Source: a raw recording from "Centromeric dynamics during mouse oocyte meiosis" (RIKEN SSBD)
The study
Confocal time-lapses of living mouse oocytes, on SUMO, PIAS ligases, Sgo2 and PP2A at centromeres, and on centromeric cohesion.

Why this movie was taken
It is one of several recordings of oocytes expressing mNeonGreen-PIAS1-CENP-C, a PIAS ligase joined to the centromere protein CENP-C, presumably to place the ligase at centromeres. Other recordings show mNeonGreen-CENP-C alone, probably the control. Left panel: fluorescence, a maximum projection of 10 planes 2.7 µm apart; green is the fusion, magenta is H2B-mCherry (chromosomes). Right panel: transmitted light, middle plane only. Each field is 30 µm wide, 0.068 µm per pixel. 59 frames, about 15 min apart, from 0 to 872.7 min; 3 are missing and black. The meiotic stage at the first frame, the mouse strain and any drug treatment are not stated. Whole-field jumps are probably the microscope re-centring on the chromosomes. Images are smoothed, gamma 0.8, with one fixed contrast per channel, so a weak channel can be mostly background; bleaching is uncorrected. Depth is lost in the projection, and objects outside the field or the planes are not seen.

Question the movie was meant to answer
In an oocyte expressing this fusion, where is the green signal over time, and how do the chromosomes behave during meiosis?

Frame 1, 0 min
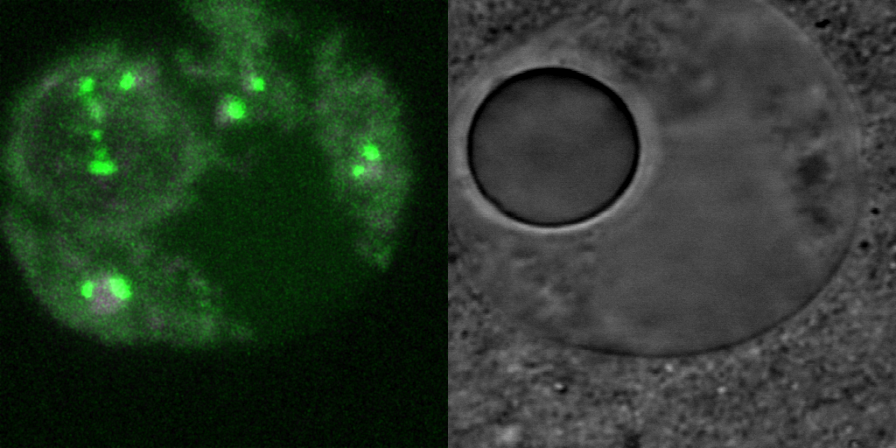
The oocyte is still in prophase I arrest: its nucleus, the germinal vesicle, is intact, with a smooth boundary against the granular cytoplasm and a single nucleolus about 11 µm across. Here the homologous chromosomes, 20 pairs in mouse, are held as bivalents by crossovers and cohesin. Normally, CDK1 activation breaks down this nucleus, and a spindle assembles and aligns the bivalents. Separase then cuts arm cohesin at anaphase I, while Sgo2-PP2A protects cohesin near centromeres so that sister chromatids stay paired until meiosis II. PIAS ligases promote SUMO attachment, so tethering PIAS1 through CENP-C asks whether extra SUMOylation at centromeres disturbs this programme; the SUMO level itself is not reported here.

The fusion is already concentrated in roughly a dozen compact foci, as expected for CENP-C. That is far fewer than the 40 centromeres of 20 bivalents, so several probably share a focus, although some may lie outside the planes. Some foci sit beside denser H2B patches, probably clustered pericentromeric heterochromatin, and several overlie the nucleolus in projection. Weaker fusion signal follows the patchy chromatin and outlines the nucleolus, leaving much of the nucleoplasm dark, so some fusion probably binds chromatin beyond centromeres. H2B is faint and the chromosomes are not yet condensed into separate bodies.

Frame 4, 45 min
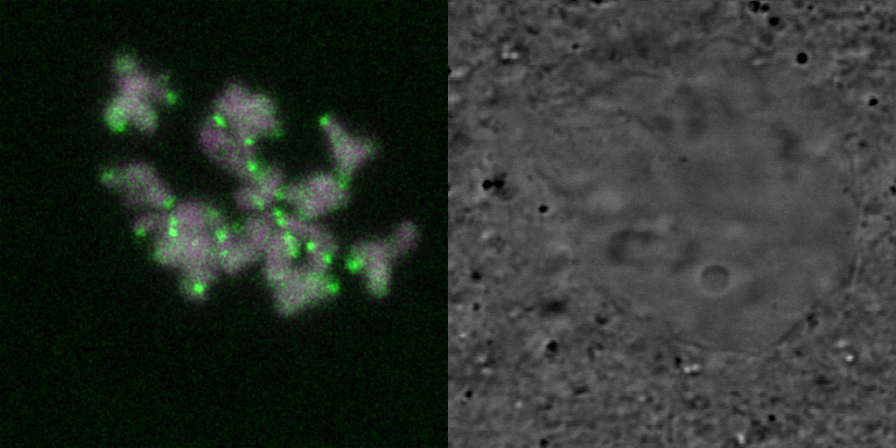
The oocyte has resumed meiosis: its germinal vesicle has broken down and the chromatin has condensed into bivalents, probably driven by CDK1. By 15 min the smooth nuclear boundary is lost or wrinkled, the large nucleolus has shrunk to a body about 3 µm across, and the fusion's nucleoplasmic haze has faded, as expected if unbound protein escapes through a permeable envelope. Chromatin is still strung along the old nuclear periphery then, but by 30 min it has gathered into a compact group of thick chromosomes. By 45 min several are separate, lobed bodies, while others touch or overlap. The clear zone still excludes cytoplasmic granules, so mixing is incomplete.

The fusion now marks some 25 to 30 smaller foci, many at chromosome tips, where mouse telocentric chromosomes carry their centromeres. This supports the earlier idea of shared foci, now dispersing. Weaker fusion remains along the arms, so the ligase is enriched at centromeres but not confined to them. The bivalents are not aligned; the spindle is unlabelled.

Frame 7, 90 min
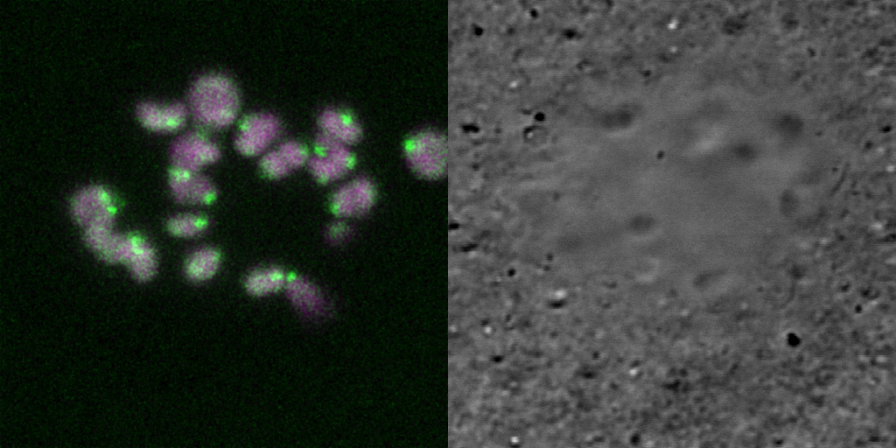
The bivalents have compacted and separated, consistent with condensin-driven shortening under high CDK1 activity. The connected, lobed chromatin of 45 to 60 min resolves mostly into short rods by 75 min, and by 90 min I count roughly 16 to 18 rounded bodies, some still touching. Several rods carry the fusion at both ends, most clearly at 75 min, as expected when the centromeres of paired homologues lie at opposite poles of a bivalent. Weaker fusion persists along the arms.

By 90 min many bivalents ring a chromosome-free space, with a few outside it. Growing microtubules have probably pushed them to the surface of an early spindle, but this could also be a chance arrangement, and no metaphase plate exists.

The nucleolar remnant is last seen at 60 min. A thin boundary, probably envelope remnants, persists in parts until 75 min, so the envelope was less completely dismantled at 45 min than I implied; by 90 min granules are encroaching on the clear zone.

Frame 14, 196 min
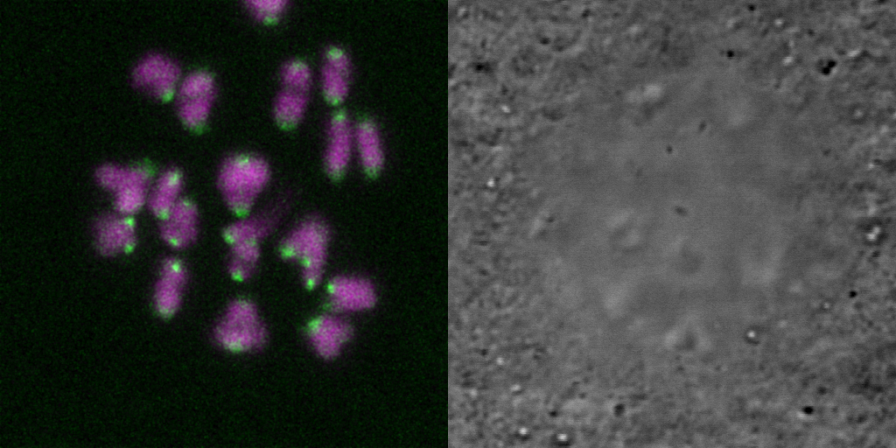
The bivalents are in prometaphase and have begun to share an orientation, but they have not congressed. The ring seen at 90 min is gone by 105 min, which weakens my early-spindle reading of it. From 150 min they spread out, reaching about 20 by 24 µm by 196 min, when many are straight rods lying roughly parallel, with the fusion at opposite ends; one is waisted, as if its homologues were joined by a chiasma. Kinetochore microtubules of an increasingly bipolar spindle are probably pulling homologous centromeres apart while arm cohesion resists. Other bivalents are tilted or bent, or carry foci on one side, so attachment is probably uneven.

I count about 18 or 19 bodies, with no clear separation of homologues. Lacking a plate about three hours after breakdown need not be abnormal without the control.

The fusion fades along the arms relative to H2B, leaving mainly centromeric foci; dissociation, bleaching or rising H2B-mCherry could contribute. The granule-poor zone persists around the chromosomes, perhaps maintained by the spindle, so the encroachment I noted was limited.

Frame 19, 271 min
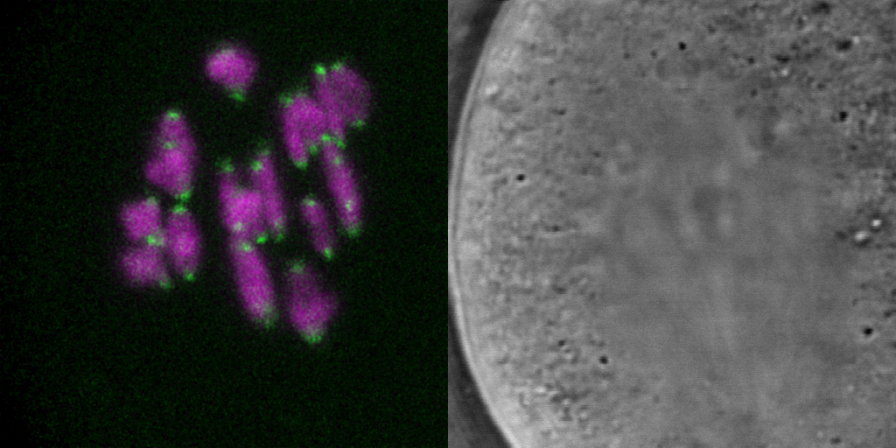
The oocyte remains in prometaphase I, but its bivalents are under more tension and are slowly drawing together along the axis they share. The longest rods reach about 5 to 6 µm between end foci from 226 min onward, against roughly 4 µm at 196 min. By 271 min many share a slightly tilted axis, with the fusion at opposite ends, so probably more are bioriented, pulled poleward while arm cohesion holds homologues together; tilt in the projection may exaggerate the lengthening. Over the same time the group shortens along that axis from about 24 to 20 µm, while its width changes little, so stretching and slow congression proceed together. Neighbours still reshuffle between frames and no plate exists; whether the fusion delays this needs the control. No homologues clearly separate.

The fusion stays at centromeres, with little on the arms.

The oocyte's edge appears at 226 min and lies about 7 to 8 µm from the nearest chromosomes by 271 min. This may be early actin-driven spindle migration, although oocyte movement or a shifted focal plane could contribute. The bivalent axis runs roughly along this cortex, not toward it.

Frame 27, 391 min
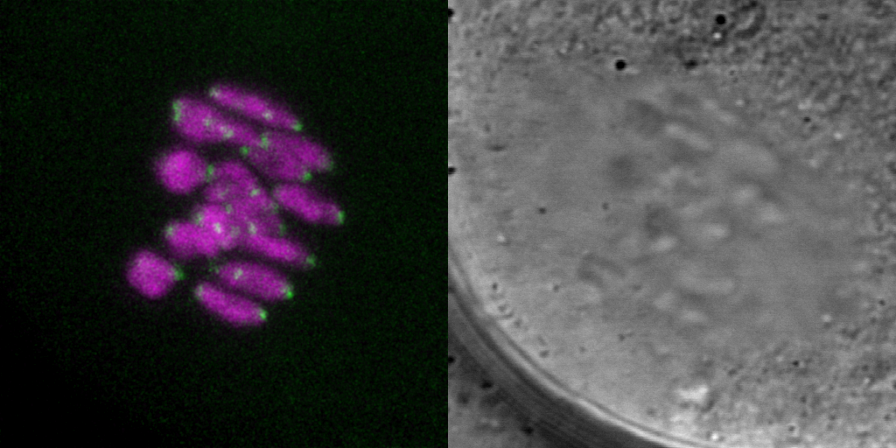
The bivalents are now congressing into a loose metaphase I plate. They stay staggered until about 316 min. By 376 to 391 min many lie side by side in one band across their shared axis, which shrinks the group from about 17 by 20 to 14.5 by 16 µm and shortens it along the axis from about 20 to 13 µm. The slow gathering under way at 271 min has therefore continued. Rods still reach 5 to 6 µm with the fusion at opposite ends, so tension probably persists and arm cohesion holds; no homologues clearly part.

Alignment is incomplete: two rounded bodies sit on one side of the band, each with its clearest focus facing the others. They are probably tilted or poorly aligned bivalents, though separated homologues cannot be excluded.

The bivalent axis turns by nearly 60°, and the adjacent cortex turns the same way, suggesting that the oocyte rolled or the spindle slid along the cortex. The nearest chromosomes are about 6 µm from it, little closer than before, so migration remains unproven.

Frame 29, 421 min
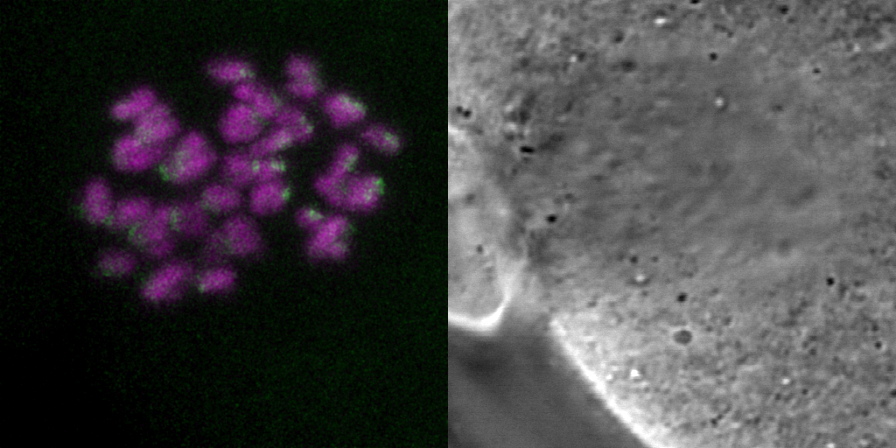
The bivalents have come apart, most likely at the onset of anaphase I. The rods of 5 to 6 µm that lay side by side are gone, and I count roughly 28 bodies, mostly 2 to 3.5 µm long, spread over about 21 by 17 µm. Separase has probably cut arm cohesin, releasing the homologues. Several bodies toward one side carry the fusion on their outer end, and several opposite carry it on theirs, as expected if centromeres lead homologues to opposite poles.

Yet the chromosomes form no two clean sets: many remain scattered between, so segregation may be asynchronous or disordered. Homologues could instead have lost cohesion without a true anaphase. The count does not require sister chromatids to have split, but overlap prevents excluding it.

The fusion remains centromeric but looks fainter and more diffuse, perhaps partly from movement during the stack. A rounded lobe, divided from the oocyte edge by a cleft, now lies beside the outermost chromosomes; it could be an early polar body, but no chromosomes are clearly inside it.

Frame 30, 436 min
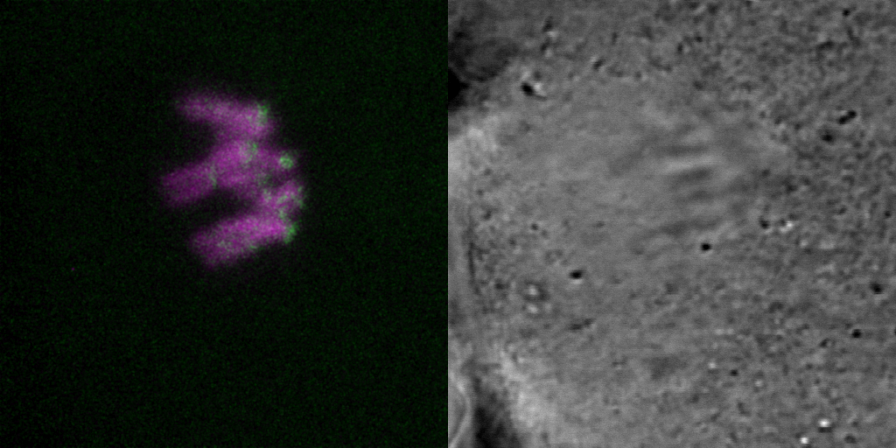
The oocyte is now in anaphase I, with one set of chromosomes gathered on the oocyte side and facing inward. The scattered bodies of 421 min are replaced by one compact group, about 9 by 12 µm. Most clear fusion foci lie on its inner side, and chromosome arms trail toward the cortex as merged bars, as expected when kinetochore microtubules pull centromeres first. This orientation implies poleward pulling; how far the set has moved relative to the cytoplasm cannot be read, because the field may have re-centred. It weakens my idea of cohesion loss without a true anaphase; the earlier disorder was at least partly transient.

The partner set is not seen. It has probably moved past the field edge toward the forming polar body: a granule-poor zone, probably the anaphase spindle, runs from the chromosomes to the cortical side, where indentations flank it. No laggards are visible in the roughly 11 µm shown there, but equal segregation cannot be confirmed, and collapse of all chromosomes into one mass remains possible.

The fusion stays centromeric through anaphase. Foci within the group may reflect overlap or trailing centromeres; sister pairing cannot be judged.

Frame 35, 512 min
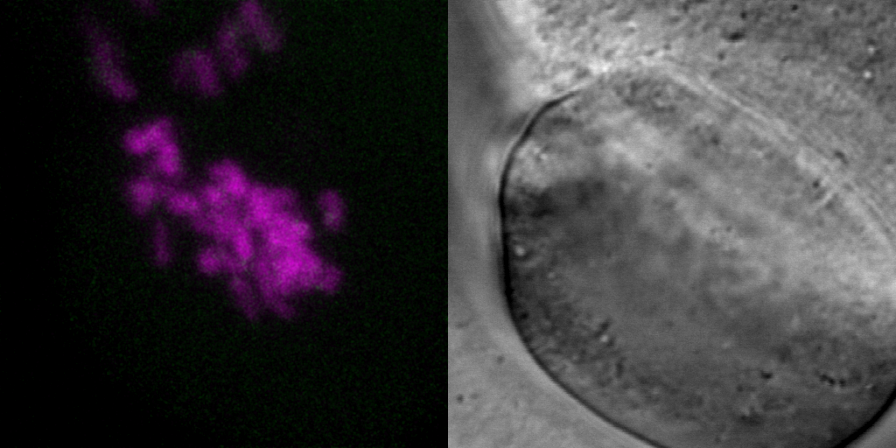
The oocyte has completed anaphase I and divided off its first polar body. The field has moved toward it, revealing at 497 min a second, H2B-bright chromosome set across the new cell boundary from the oocyte's set. By 512 min this set lies within a rounded cell outline at least 25 µm across. That is ordinary for a first polar body, which in control mouse oocytes is about 41 to 43% as wide as the oocyte (PMC7341875), although this oocyte's full diameter is not in view. The second set makes the collapse into one mass that I kept open at 436 min unlikely, though equal segregation is unproven.

The oocyte's set stays compact until 481 min, with many fusion foci still on its inner side and a faint piece toward the cortex, possibly a lagging chromosome. Within 15 min it loosens into scattered, lobed bodies, probably as the anaphase spindle is remodelled for meiosis II. Their state could also reflect weakened centromeric cohesion, but sister separation cannot be judged.

Fusion foci weaken in the oocyte and are not evident on polar body chromosomes, through protein loss, bleaching or poorer optical access.

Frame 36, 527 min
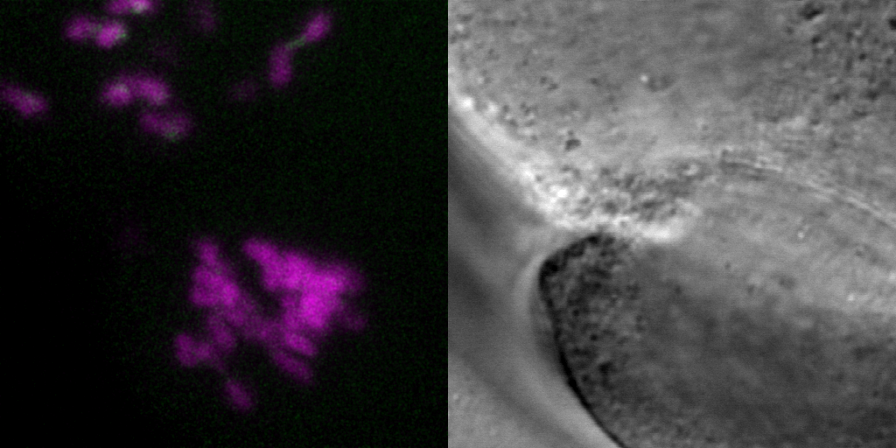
The oocyte has passed into early meiosis II, and at least some sister chromatids now look like dyads still joined near their centromeres. Several of its scattered chromosomes are paired lobes with the fusion at or near their junction, the arrangement expected for telocentric sisters. In one pair, about 4 µm between lobe centres, a thin fusion-positive thread of roughly 1.5 µm links the two. It may be centromeric chromatin stretched by microtubules pulling the sisters apart, with cohesion holding or partly yielding. Two separate chromosomes with abutting centromeres would look similar. No plate is evident, but many chromosomes lie outside the field.

The oocyte's foci are sharp again, so their weakness at 512 min was at least partly optical rather than lasting protein loss. In the polar body, chromosomes remain clustered within about 12 µm, H2B-bright but without evident fusion. Selective loss there is possible, though local imaging depth could still contribute. A clear cleft separates the two cells.

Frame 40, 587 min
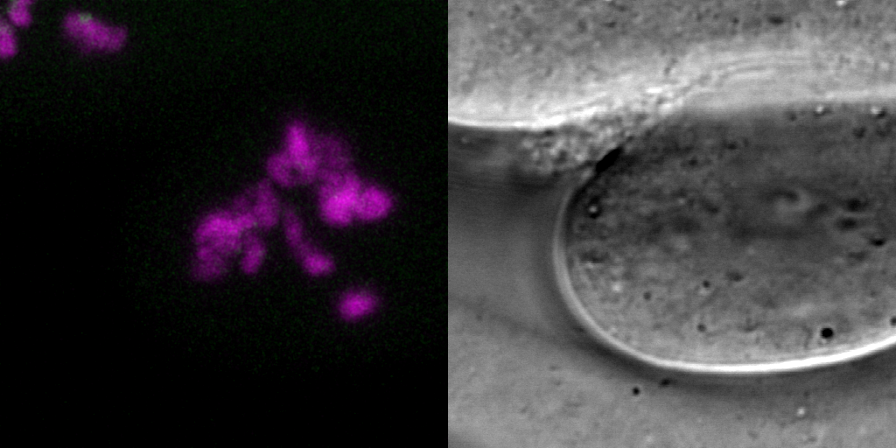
The polar body keeps its chromosomes condensed rather than rebuilding a nucleus, but their arrangement is changing. They surround a small central space at 542 min, then fall into two uneven groups by 557 min, with one body about 2.5 µm across lying apart from then on. By 587 min the groups touch again and look more clumped. Residual microtubules may be moving them; the incomplete split is not good evidence that sisters segregated. They still show no evident fusion foci.

The polar body now has a smooth, rounded end, about 18 µm deep and at least 22 µm long, consistent with the size seen at 512 min, although focal plane affects the measurement.

The oocyte's chromosomes mostly lie outside the field, which seems to follow the polar body. Those visible remain compact, some with fusion foci, so the protein persists there. The stretched thread of 527 min is not seen again, but I cannot follow that pair, and a metaphase II plate cannot be judged.

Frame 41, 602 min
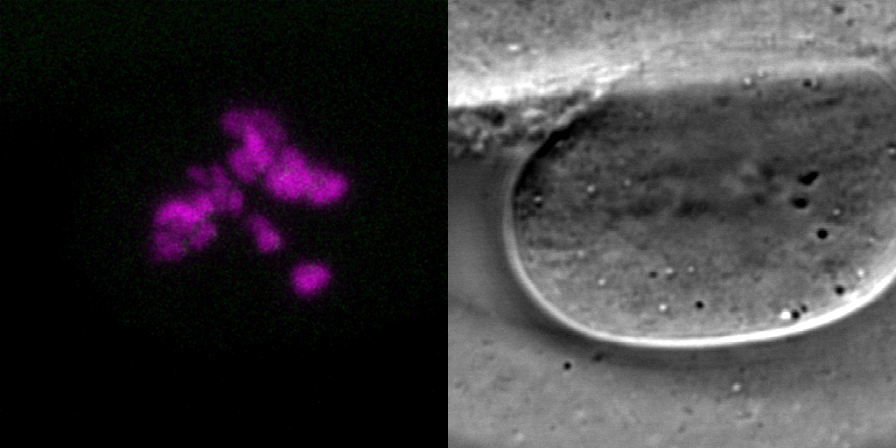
The polar body's chromosomes are still condensed and only slightly rearranged, so this cell has neither rebuilt a nucleus nor clearly separated its chromosomes. The two uneven groups that touched at 587 min now have a narrow gap between them, and the isolated body of about 2.5 µm remains apart. A rod beside the groups shortens from roughly 5 to 6 µm to about 4 µm, perhaps by tilting in depth or relaxing after being pulled. The overall displacement matches that of the cell outline, so it is not transport within the cell. Such reversible regrouping fits weak forces from leftover microtubules better than an organised division.

The polar body's far end now begins to curve into view, giving a length of about 26 µm and a depth near 18 µm, an ordinary size for a first polar body.

Its chromosomes carry at most very faint fusion foci. The oocyte's chromosomes have left the field, so neither their fusion signal nor their meiosis II alignment can be assessed.

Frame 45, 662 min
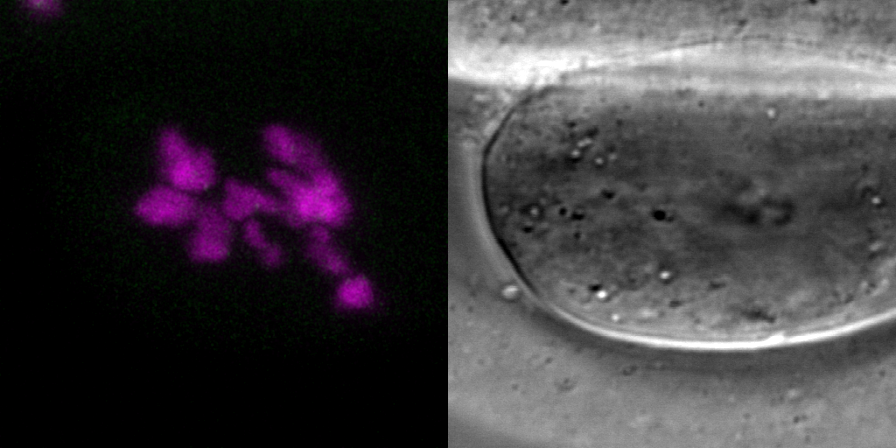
The polar body is still shuffling condensed chromosomes without rebuilding a nucleus or completing a division. Little changes until 617 min. By 632 min the clusters loosen and a small body appears between the groups, and most of the rearrangement falls between 632 and 662 min. One group is now three or four splayed lobes, the other a denser mass, with smaller bodies between them. The body that had lain apart is now linked to the dense mass by a fainter string of chromatin. It shifted about 4 µm while the cell's rounded end barely moved, so chromosomes really moved within the cell, although tilting in depth may contribute. Residual microtubules are a likely cause. Because chromatin still bridges the groups, this is not clear sister segregation.

The polar body's chromosomes carry only faint specks of fusion, much weaker than the oocyte's foci. A chromosome enters the field edge on the oocyte's side of the boundary with some fusion, but too little is visible to judge meiosis II alignment.

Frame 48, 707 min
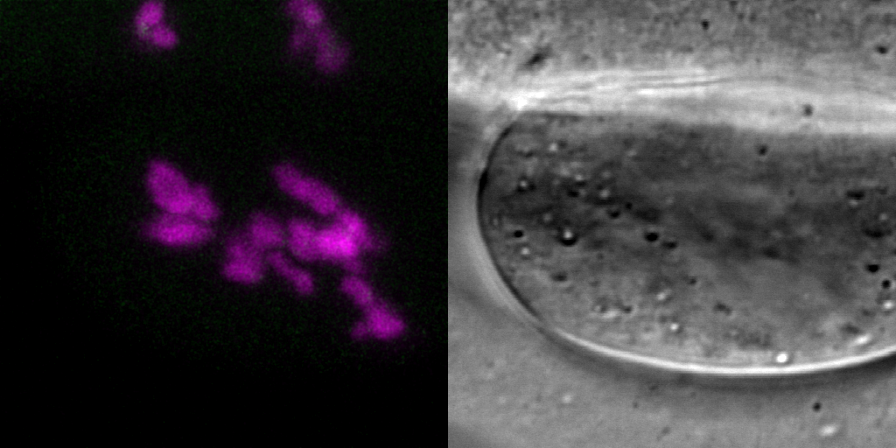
The polar body's chromosomes shift mainly by 677 min, then largely hold their arrangement, still condensed and without a rebuilt nucleus. One lobe leaves the splayed group to lie beside the small central bodies, opening a narrow gap. The compact distal body becomes a crosswise bar, perhaps by turning in depth. The string I described as bridging chromatin now resolves into a short rod next to that bar, so it was probably separate chromosomes lying end to end. No two matched sets form, as weak forces from residual microtubules would predict, rather than an organised anaphase.

Across the boundary, the oocyte's chromosomes come partly into view, mostly because the field shifts. Two clusters lie about 11 µm apart, with faint fusion signal, so they do not form one compact plate here. With the rest unseen, this could be prometaphase II disorder or scattered single chromatids. A few faint fusion specks recur at the same places on polar body chromosomes from 692 to 707 min, so a trace of centromeric fusion probably remains there.

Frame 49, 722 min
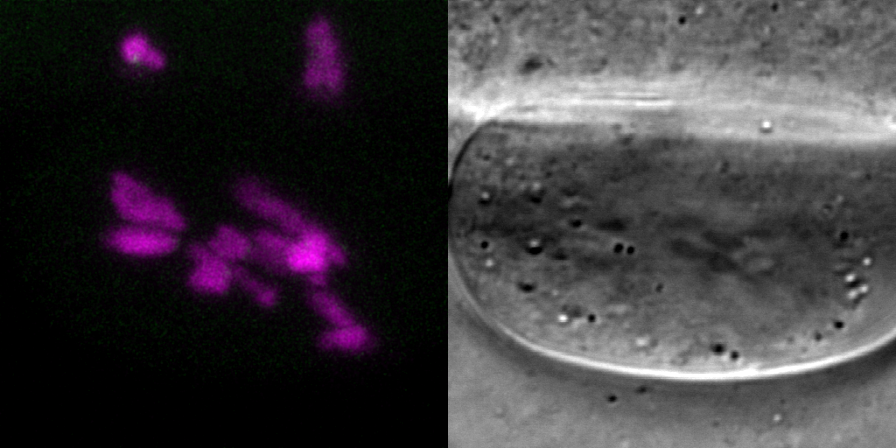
The polar body's chromosomes change little: they stay condensed and mostly move with the cell, so nothing here suggests an organised division or a rebuilt nucleus. The splayed lobes close into two bodies lying side by side, the dense mass becomes more compact, and the long rod above it blurs, probably by turning or sinking in depth. Any fusion foci on them are too faint to confirm at this time, so the trace of fusion seen up to 707 min is neither strengthened nor excluded.

The oocyte's chromosomes are more informative. The two clusters of 707 min are now fully in view as isolated bodies, about 3 µm and 5 to 6 µm long, still some 12 µm apart, with no chromatin visible between them. They are therefore not the edges of larger masses, which favours scattered chromosomes over two segregating sets, although most of the complement is unseen. The smaller body keeps a fusion focus, so centromeric fusion persists in the oocyte. The longer body's blunt, slightly forked end may be two chromatids side by side, but it shows no clear focus, so pairing cannot be judged.

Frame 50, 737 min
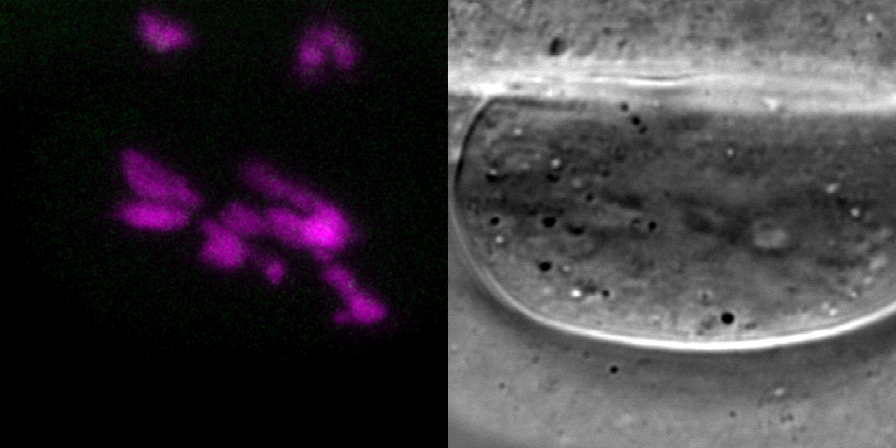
The oocyte's longer chromosome now looks more like a dyad, two sister chromatids still joined at one end. At 722 min it was a rod with a slightly forked end. It now forms an arch or inverted V about 3.5 to 4 µm across, with the two lobes meeting on the side away from the polar body. Turning in depth probably exposes the arms, although they may also have splayed. Telocentric sisters held by centromeric cohesion would look like this, but without a clear fusion focus at the junction, two touching chromosomes or one bent chromosome cannot be excluded. The other chromosome keeps only weak fusion signal and remains about 11 µm away, so no plate is forming here.

The polar body's chromosomes mostly move with the cell and stay condensed, with at most faint fusion foci; one small central body separates more clearly. A pale, refractile oval about 2.5 µm across overlies the densest H2B mass. It is probably that chromatin coming into focus or a vesicle, not a rebuilt nucleus.

